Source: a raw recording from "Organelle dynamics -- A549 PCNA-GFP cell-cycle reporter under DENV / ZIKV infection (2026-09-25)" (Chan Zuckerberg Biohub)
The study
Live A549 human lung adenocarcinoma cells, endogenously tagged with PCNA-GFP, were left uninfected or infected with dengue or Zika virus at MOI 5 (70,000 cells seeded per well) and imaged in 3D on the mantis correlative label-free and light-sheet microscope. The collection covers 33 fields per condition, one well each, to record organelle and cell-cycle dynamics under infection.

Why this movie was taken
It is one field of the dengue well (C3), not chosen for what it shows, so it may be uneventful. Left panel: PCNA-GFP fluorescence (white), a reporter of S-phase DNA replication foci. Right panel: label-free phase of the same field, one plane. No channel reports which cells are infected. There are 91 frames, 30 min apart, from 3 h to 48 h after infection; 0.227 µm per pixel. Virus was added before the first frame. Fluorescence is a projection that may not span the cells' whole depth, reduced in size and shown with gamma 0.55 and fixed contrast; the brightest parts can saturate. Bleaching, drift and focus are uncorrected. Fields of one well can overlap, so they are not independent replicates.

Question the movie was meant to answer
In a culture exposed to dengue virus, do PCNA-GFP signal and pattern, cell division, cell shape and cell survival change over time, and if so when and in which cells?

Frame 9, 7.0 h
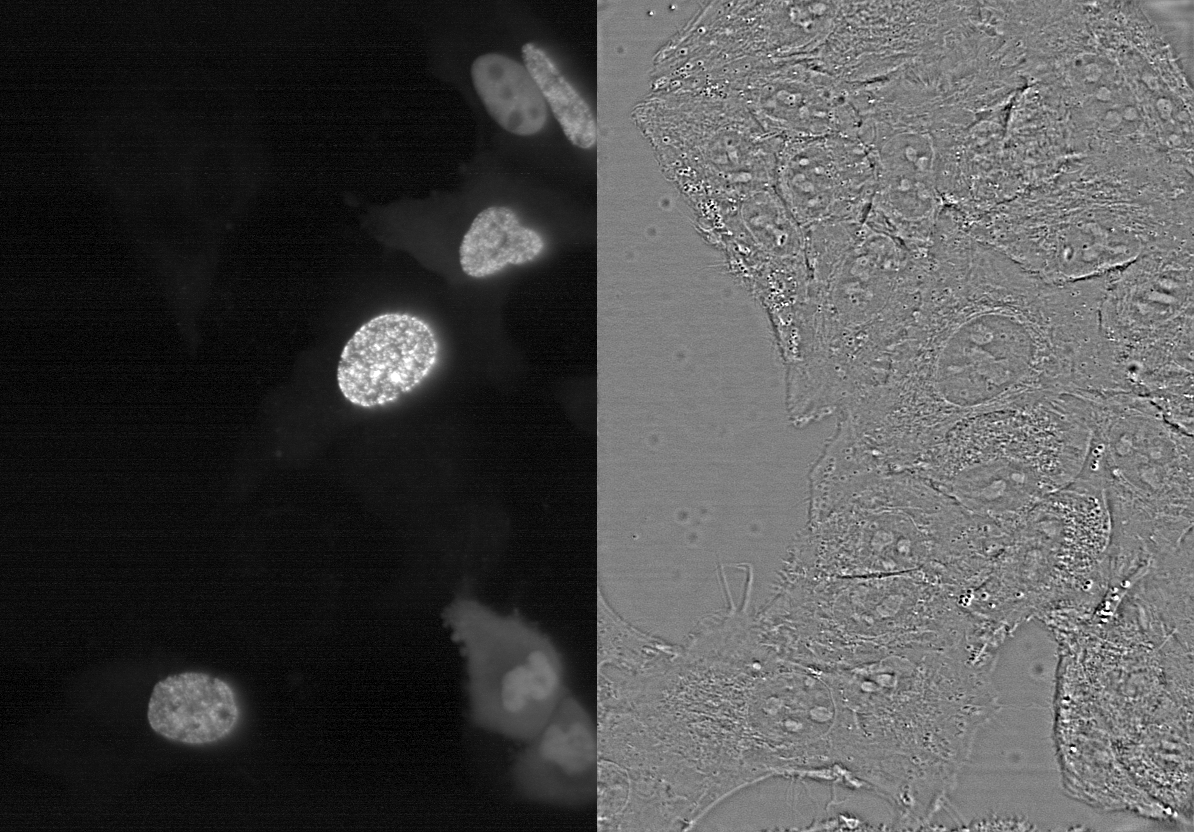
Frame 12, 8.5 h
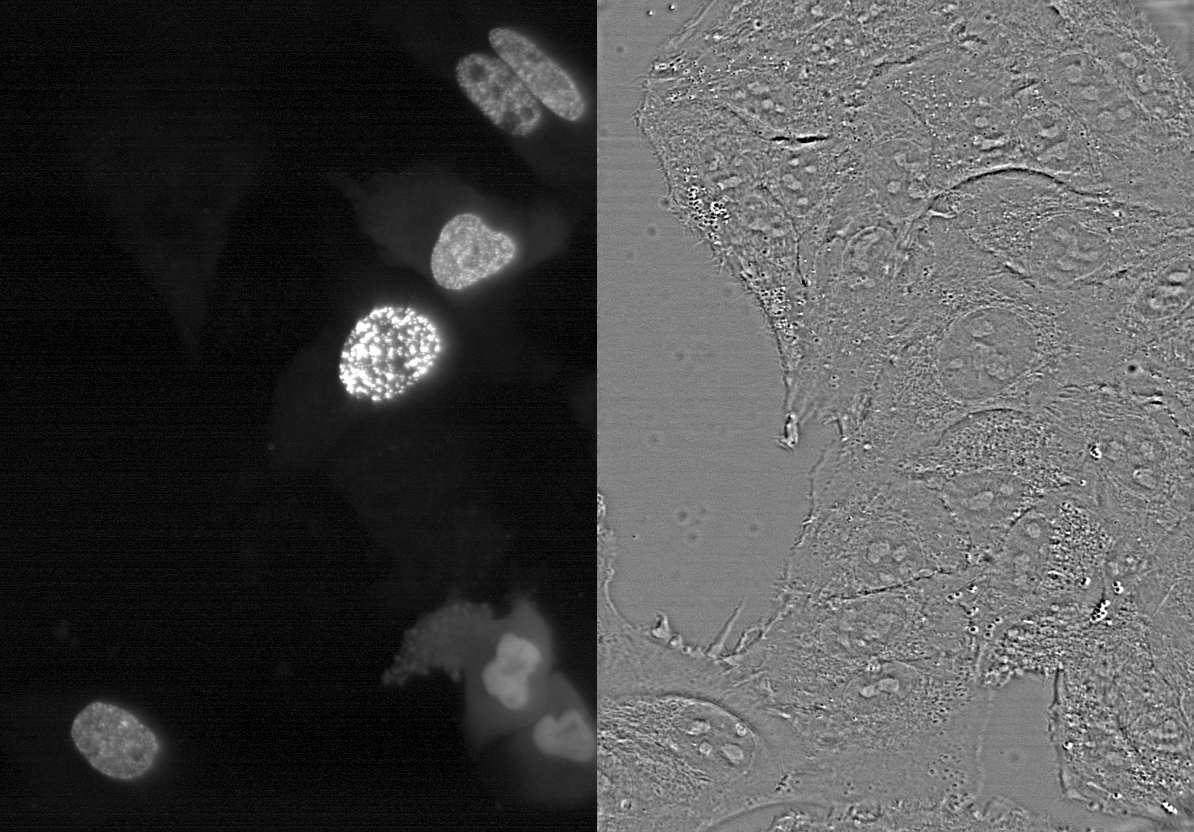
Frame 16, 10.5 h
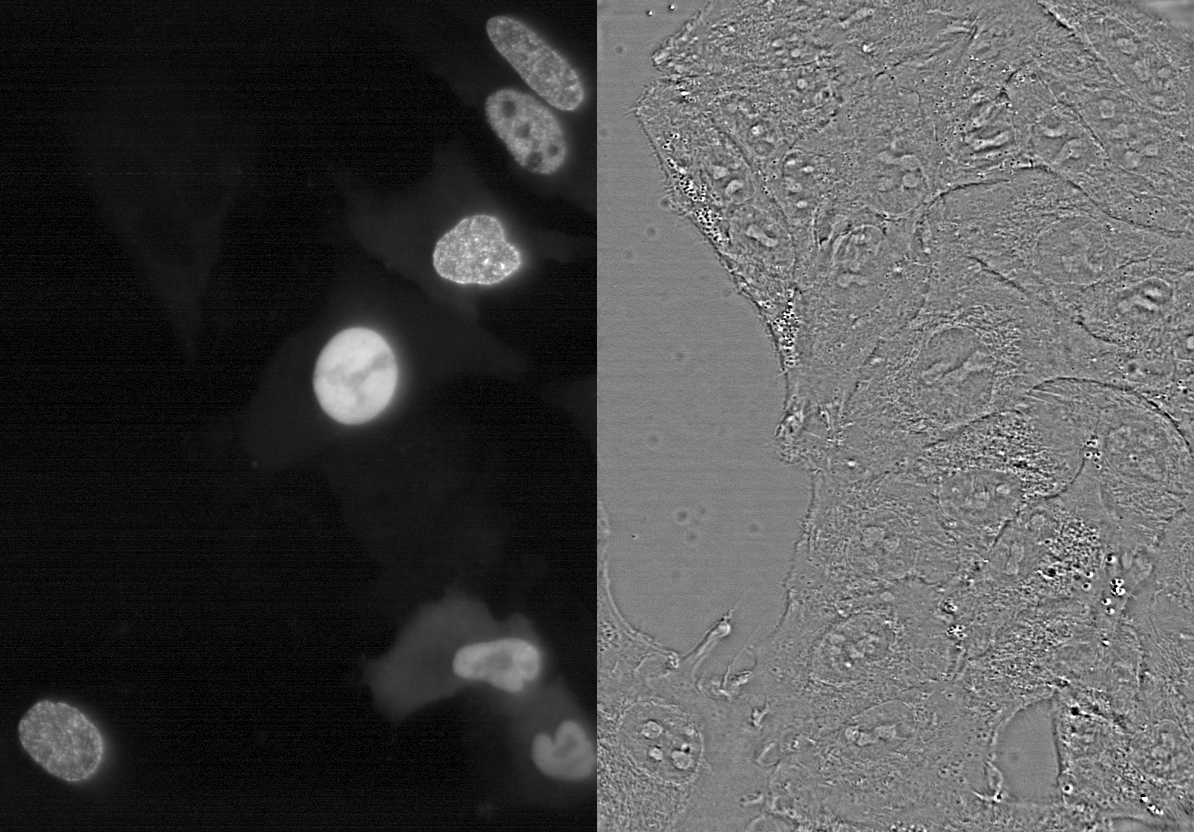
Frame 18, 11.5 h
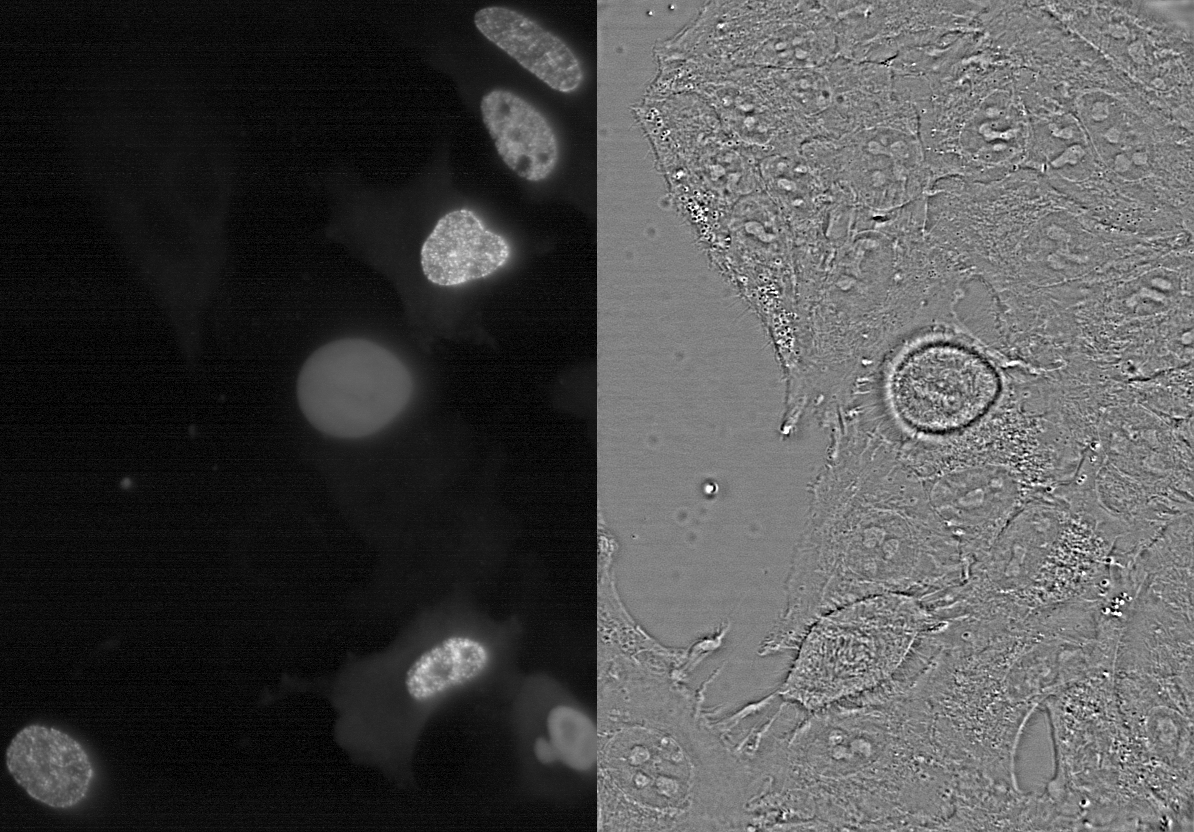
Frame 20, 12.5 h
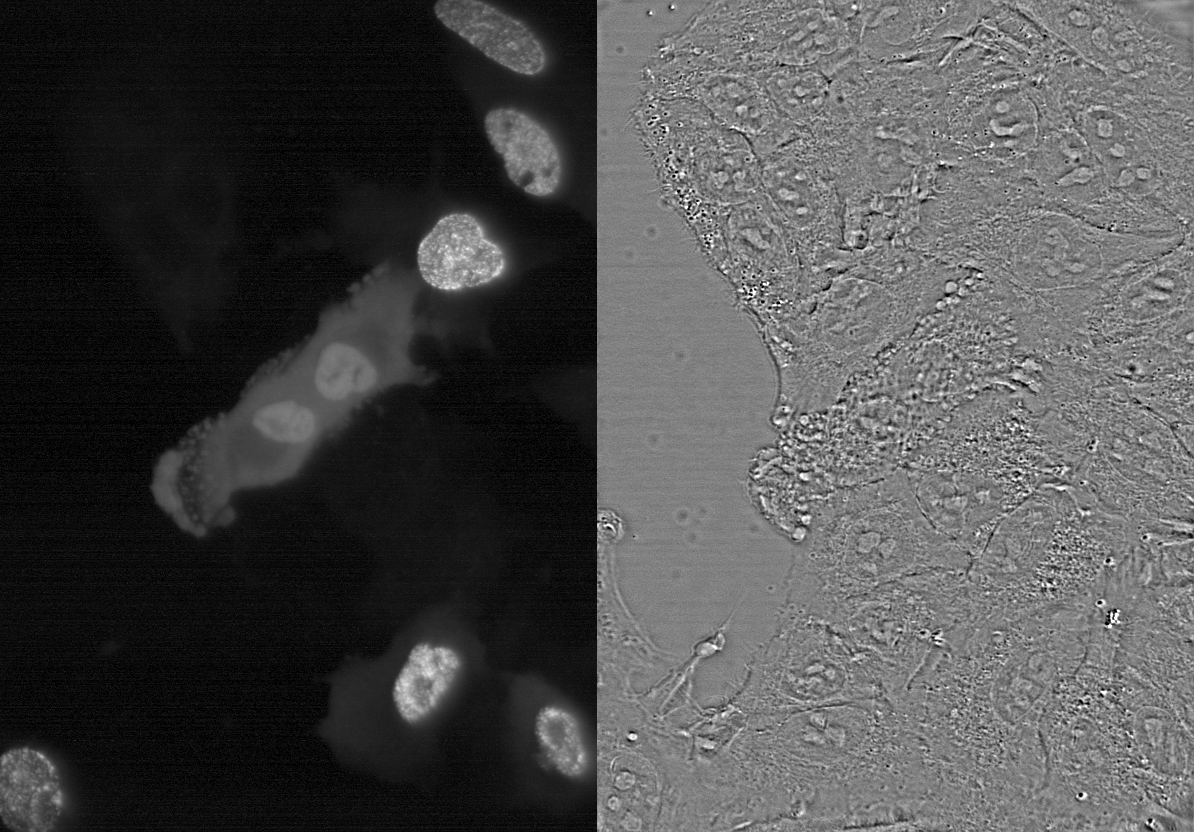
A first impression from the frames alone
S phase that ends without coarse late-S clusters is followed by death, not mitosis. Seen: the central (8.0-9.0 h), indented (about 15.5-16.5 h) and lower (about 27 h) nuclei pass through large, separate foci, turn smooth and divide. The lower-left nucleus also shows sparse late foci but leaves the field. The lower-right nucleus loses its texture by about 25 h, the inner daughter is smooth by 28.0 h and the outer daughter by 34.0 h, all without a clear coarse-cluster stage. None divides in view; all are shrinking, fragmenting or blebbing at 26.0, 28.5 and 37.0 h. Known: coarse foci mark late heterochromatin replication. Inference: these cells may unload PCNA before finishing their DNA, through checkpoint or stress signalling, so their smooth nuclei may not be true G2. Few cells, 30 min sampling and one nucleus near the field edge limit confidence.

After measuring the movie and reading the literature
DNA replication signal fades early in dengue-well cells
In three films from one dengue-exposed well, 7 of 17 nuclei lost their DNA-copying spots without the usual coarse final stage and 6 of those 7 then died, and in 5 nuclei the spots vanished for two to three and a half hours and came back, whereas all 21 completed rounds in three uninfected films ended with the coarse stage; whether dengue itself caused this was not tested.

What could not be tested comes first. No channel shows infection, DNA synthesis or DNA content, there is one well per condition, and the projection may not span the nucleus. Cause and mechanism are therefore inference.

In an unperturbed S phase PCNA foci begin fine, dip in contrast, then grow into large late clusters before the nucleus turns smooth within one or two frames. All 21 completed S exits in three uninfected fields ended at high texture (0.163-0.277), early and late in the films. Dengue-well nuclei finishing S early mostly did the same and divided.

The first reader's three nuclei differ. The lower-right nucleus and both daughters of the 12 h division end S at 0.093-0.108, fading with no coarse stage at 30 min sampling, and are condensing or blebbing by about 26, 28.5 and 37 h. It repeats in both other dengue-well fields: 7 of 17 exits lack the final coarse stage, and 6 of those 7 cells died. After 16.5 h it is 6 of 8, against 0 of 16 uninfected. Scoring was mine and not blind, two are sisters, and one of the seven had touched the control minimum before a dip.

The simple rule in the title fails. One nucleus made coarse clusters, went smooth and died 6.5 h later; one died while still coarse; one faded without clusters and was alive at 48 h.

The tools added something. Five nuclei lose most foci and regain them 2-3.5 h later. The inner daughter is smooth at 22-24 h and textured again at 24.5 h; the lower nucleus dips at 17.5-19.5 h, recovers, makes late clusters and enters mitosis. Four of the five died. A strict automatic search found four such nuclei in the dengue well and none in more uninfected frames, chance 0.03. GFP total changes little and neighbours keep their foci. Yet edge sharpness also fell, by half in one nucleus, so movement out of the projected depth is not excluded there; in two others the edge hardly changed.

'Premature unloading' is thus a fair description, not a proven event, and a checkpoint exit to false G2 is one option. Reversible PCNA loss looks like hydroxyurea stalling and restart (PMC11765805). The window matches PKR-dependent translation arrest in dengue-infected A549 cells (PMC10653888), and the stress response reversibly slows DNA synthesis (PMC7366693), though it need not unload PCNA. Early apoptosis may explain fades just before death.

Nine searches found no such report; the tenth, most direct one was refused.

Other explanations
The causal rivals overlap, so the figures need not sum to 100%.
1. Local focus, or nucleus leaving the projected depth. For: the projection may not span the cell; edge sharpness falls in the dips, by half in C_3_0211 track 0 (0.318 to 0.166) and about a quarter in C_3_0139 track 10 (0.208 to 0.158). Against: it hardly moves in others (main lower 0.118 to 0.105; C_3_0211 track 1 0.138 to 0.124 while texture falls 0.164 to 0.05); nucleoli stay visible; neighbours stay sharp; the edge measure is itself raised by peripheral foci. Not excluded for C_3_0211 track 0. 15%.
2. A short coarse stage missed at 30 min. Against: uninfected texture rises over about 5-10 frames and 21/21 are caught; failing nuclei decline. 5%.
3. PCNA release as an early step of apoptosis. For: some die 1-4 frames after the last fade (inner daughter; C_3_0139 track 10). Against: others stay smooth for hours, one alive at 48 h; dips recover. 25% for the final fade.
4. Checkpoint/p21 exit with G2-like 4N nucleus (first reader). For: long-lived smooth nuclei. Against: reversal within hours. 25%.
5. Nucleotide shortage or other fork stress: hydroxyurea gives the same look (PMC11765805). 20%.
6. Well or light effect, not dengue. For: one well per condition. Against: uninfected cells imaged the same way finish S normally late in the film. 20%.
7. Generic death in S. Uninfected C_2_0050 track 5 and C_2_0138 track 10 die or shrink while still textured, without smoothing first (n = 2).

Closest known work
Nearest opened: PMC7366693 (passages): activating the integrated stress response cuts EdU incorporation and fork progress within 1 h, reversible; speculates about virus infection via PKR. Differs: drug-induced, fixed cells/fibres; no live PCNA, virus or fate in the passages read. 
PMC11765805 (opened in passages): live PCNA, rapid focus loss on hydroxyurea and prompt restart in the same HeLa cell. Same visual signature; differs: drug, no virus. 
PMC10653888 (opened in passages): DENV4 in A549, PKR-dependent p-eIF2alpha after 12 h, peak 24 h, translation arrest. Same cell line and time window; no DNA replication in the passages read.
What is left as new: reversible and then final loss of PCNA foci in single cells of a dengue-exposed culture, with fate.
Abstract only: PMC9093132 (Zika, mitotic catastrophe in neural progenitors); PMC5464964 and PMC3447815 (PCNA as live S-phase reporter); PMC2045667 (dengue unfolded protein response in A549); PMC7349641 (p21 and PCNA).
Nine searches ran and the tenth was refused; the refused one was the most direct, on live PCNA in RNA-virus infection. 'Not found' rests on nine searches.

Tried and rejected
Global defocus, frame repeats and bleaching as sole cause: rejected. Strict rule 'no coarse clusters = death, clusters = mitosis': rejected by C_3_0211 track 1 (coarse f27-30, smooth f31-43, dead f44), main upper-right (coarse then dead in S) and C_3_0139 track 15 (no clusters, alive at 48 h). 'A dip means death': rejected by the main lower nucleus. Shorter S: weak, 11.75 h median (7.5-15.5, n=6) vs 14.5 h (11.5-22, n=16), overlapping. Spot-to-median ratio: separates weakly (p = 0.047). A check scored late exits as 7/9; one was before the cut-off, corrected to 6/8. Partial dips counted as weak, not as dips: main outer daughter f51-53, C_3_0139 track 8 f28-30, main lower-right f37, and in the uninfected C_2_0050 track 11 one partial frame near f71. The detector misses shallow, single-frame and crowded cases. Overlap of the dengue fields was not formally registered; layouts and timings look distinct.

